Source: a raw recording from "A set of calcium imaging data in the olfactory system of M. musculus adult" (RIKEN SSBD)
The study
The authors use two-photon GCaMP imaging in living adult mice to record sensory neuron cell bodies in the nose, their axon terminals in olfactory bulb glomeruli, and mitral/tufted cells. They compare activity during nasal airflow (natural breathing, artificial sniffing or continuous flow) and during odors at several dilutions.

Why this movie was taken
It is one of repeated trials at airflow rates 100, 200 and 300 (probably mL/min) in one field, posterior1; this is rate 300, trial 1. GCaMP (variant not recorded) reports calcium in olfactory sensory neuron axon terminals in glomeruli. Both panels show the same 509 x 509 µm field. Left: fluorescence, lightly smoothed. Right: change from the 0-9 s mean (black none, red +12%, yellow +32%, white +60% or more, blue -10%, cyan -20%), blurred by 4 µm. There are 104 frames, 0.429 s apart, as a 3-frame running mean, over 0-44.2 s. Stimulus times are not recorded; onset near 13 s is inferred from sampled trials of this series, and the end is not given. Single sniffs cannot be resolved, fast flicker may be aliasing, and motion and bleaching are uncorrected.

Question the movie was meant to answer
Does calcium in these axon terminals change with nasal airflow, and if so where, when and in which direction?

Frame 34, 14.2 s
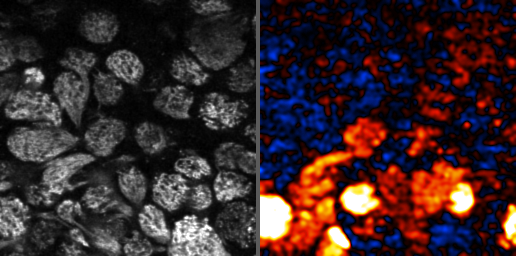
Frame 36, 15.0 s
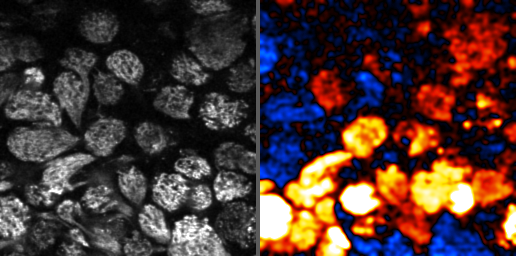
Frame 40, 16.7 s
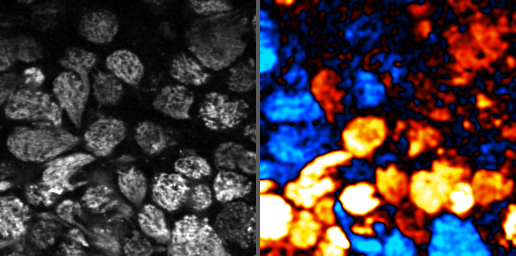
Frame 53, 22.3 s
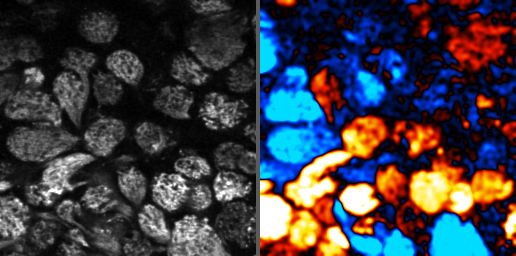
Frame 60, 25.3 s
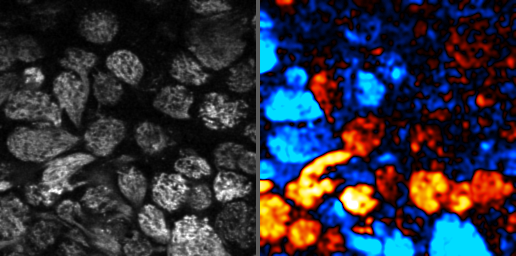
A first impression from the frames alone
One glomerulus switches from excitation during flow to a long undershoot after flow. Seen: these terminals rise with the early responders, weaken steadily during flow, and cross to clearly below baseline at about 24.9-26.2 s, when neighbouring excited terminals are only returning to rest. The deficit is disc-shaped and roughly matches the earlier rise. It is visible around 33-36 s and mostly gone by 42-44 s. The notes described terminals in this area only as fading. Inference: a slow suppressive process may build during flow, hidden by excitation and exposed when drive stops. Candidates are afterhyperpolarization or post-adaptation silence in the sensory neurons, and GABA-B or D2 inhibition of the terminals. It would link the 'excited' and 'suppressed' classes as different mixes of the same two processes. A depth shift, or signal from the low axon streak beside it, could contribute.

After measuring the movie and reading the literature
One glomerulus brightens with airflow, then dips below
In a mouse's smell centre, one small cluster of nerve endings brightens when air flows through the nose and dips below its resting level after the flow, in all four repeats at the strongest flow, but the recordings cannot say whether the dip comes from the same nerve endings or from others mixed in with them.

What could not be shown comes first: these recordings do not tell whether one set of axons does both things. The deciding tests (responses through depth, labelled single axons, GABA-B or D2 block, cell-body imaging) cannot be run on the files, and the kinetic test that could be run did not decide.

What is seen is solid but narrow. In this field many sensory glomeruli brighten with airflow, while others, with the axon bundles, dim slowly by 20-35% and take more than 15 s to recover. One small glomerulus rises about 50%, sags to about 20% while air flows, and falls below rest at 24.0-24.5 s in 4 of 4 trials at rate 300. At 26-32 s it is 5-10% below rest after correcting for slow drift, outside the range of sham baseline windows in each trial, though only just in trial 2. Neighbours are then still above rest. The single trial at 200 shows a smaller dip and the single trial at 100 a marginal one. The dip is in the glomerulus and not in the gaps around it, and its fine pattern is kept. Motion, frame averaging and display do not explain it; slow drift enlarges it in two trials. Almost no other excited place in the field does this.

For the cause, a negative slow component is needed besides excitation: for all 130 excited tiles used as templates, excitation alone fits the 300 trials worst. Adding the suppressed trace from elsewhere helps at 300 but is unreliable at 200 and 100 (74 and 63 of 130). An undershoot built from the excitation itself fits 300 better in 117 of 130, yet helps at 100 in only 16 of 130. I withdraw an earlier point that the 100 trial dips during flow; after drift correction it barely does.

I still lean slightly, about 50%, to excitation plus the ordinary slow suppression, because a suppressed streak is joined to this glomerulus and suppressed tissue runs below it. Simple sideways bleed is excluded, as the dip is strong on the far side; overlap in depth is not. Against an own-activity undershoot, neighbours excited far more strongly show no clear dip.

The nearest opened work is in fly sensory terminals, where post-stimulus inhibition follows odor (PMC4994068). The likely source paper is unread. What is left as new is one mouse glomerulus with an airflow rise and long dip: a new case of a known kind.

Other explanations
1. Undershoot made by the terminals' own activity (afterhyperpolarization, post-adaptation silence), about 35%.
For: best of the three models for 117 of 130 templates at rate 300 and better than excitation alone in 104 of 130 at rate 200.
Against: better than excitation alone in only 16 of 130 at rate 100; neighbours excited to about +190% have no clear dip (low glomerulus, drift-corrected 34-44 s: -2 to +3%); early rise and later dip are not inversely related across pixels (split-trial correlations 0.02 and 0.48). The integral has a free time constant, which helps it at rate 300.

2. Different axons mixed in the section, about 30% (sub-case of the best explanation).
For: the streak and the glomerulus form one arch, and suppressed tissue continues underneath.
Against: the dip is -12% at x=60-62, about 25-35 um from the streak, and weaker (-7 to -9%) in between, so lateral bleed alone fails. Overlap in depth is untested.

3. Axial drift or bleaching as the main cause, about 10%.
For: quiet tiles drift; dips in 300 trial 2 and 200_4 are small.
Against: all four 300 trials exceed their sham range after correction; the pattern is kept and the gaps do not fall.

4. GABA-B or D2 inhibition of terminals: a possible cause of the slow part in the same-axon account; untested, no separate probability.

Remainder, about 5%: other causes.

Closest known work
Nearest opened: PMC4994068. Drosophila sensory axon terminals: at the lowest odor intensity presynaptic calcium shows an increase and then post-stimulus inhibition; GABA receptors shape the post-offset hyperpolarization. Same: sensory terminals, rise then inhibition after offset. Different: fly, odor, seconds, and low intensity, whereas here it is clearest at the highest airflow. Left as new: an airflow case in one mouse glomerulus among neighbours that do not do it.

PMC7335155 (opened): mouse sensory terminals and cell bodies, GCaMP3, odor antagonism; names GABA-B or D2 suppression of terminals. No airflow rise-then-dip in passages read.
PMC13223235 (opened): GABA-B block raises odor responses in mouse sensory terminals; describes tonic presynaptic inhibition. No undershoot in passages read.
PMC8578712 (opened): mitral/tufted suppression persists under GABA-B block; other cell type.
PMC6597857 (opened): suppression by clean-air inhalation in superficial tufted cells, not sensory terminals.
PMC9352350, PMC11021479, PMC8085013, PMC8007577, PMC10904487 (opened): no matching result in passages read.
Inagaki et al. 2020: not opened.
PMC2566846, PMC1282456: not in the open collection.

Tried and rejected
- Lateral bleed from the streak as sole cause: rejected.
- Surrounding haze: rejected.
- Lateral motion: rejected.
- Drift only: rejected as the whole cause, but it inflates the raw dip in trials 1 and 3.
- My own argument that superposition predicts the other rates: rejected; depends on the template.
- My own argument from a dip during flow at rate 100: withdrawn.
- Uniqueness: of 231 tiles excited early and late in all 300 trials, 11 dipped below -4% in at least 3 of 4; 8 in or beside this glomerulus, 2 near (176,168) at about -5% and positive in trial 2, 1 at the border with the suppressed bundle. After drift correction the 12 lowest of 237 excited positions all lie in, beside or just below it, some mixing excited and suppressed tissue.
- Checks returned no output; reruns are checks.

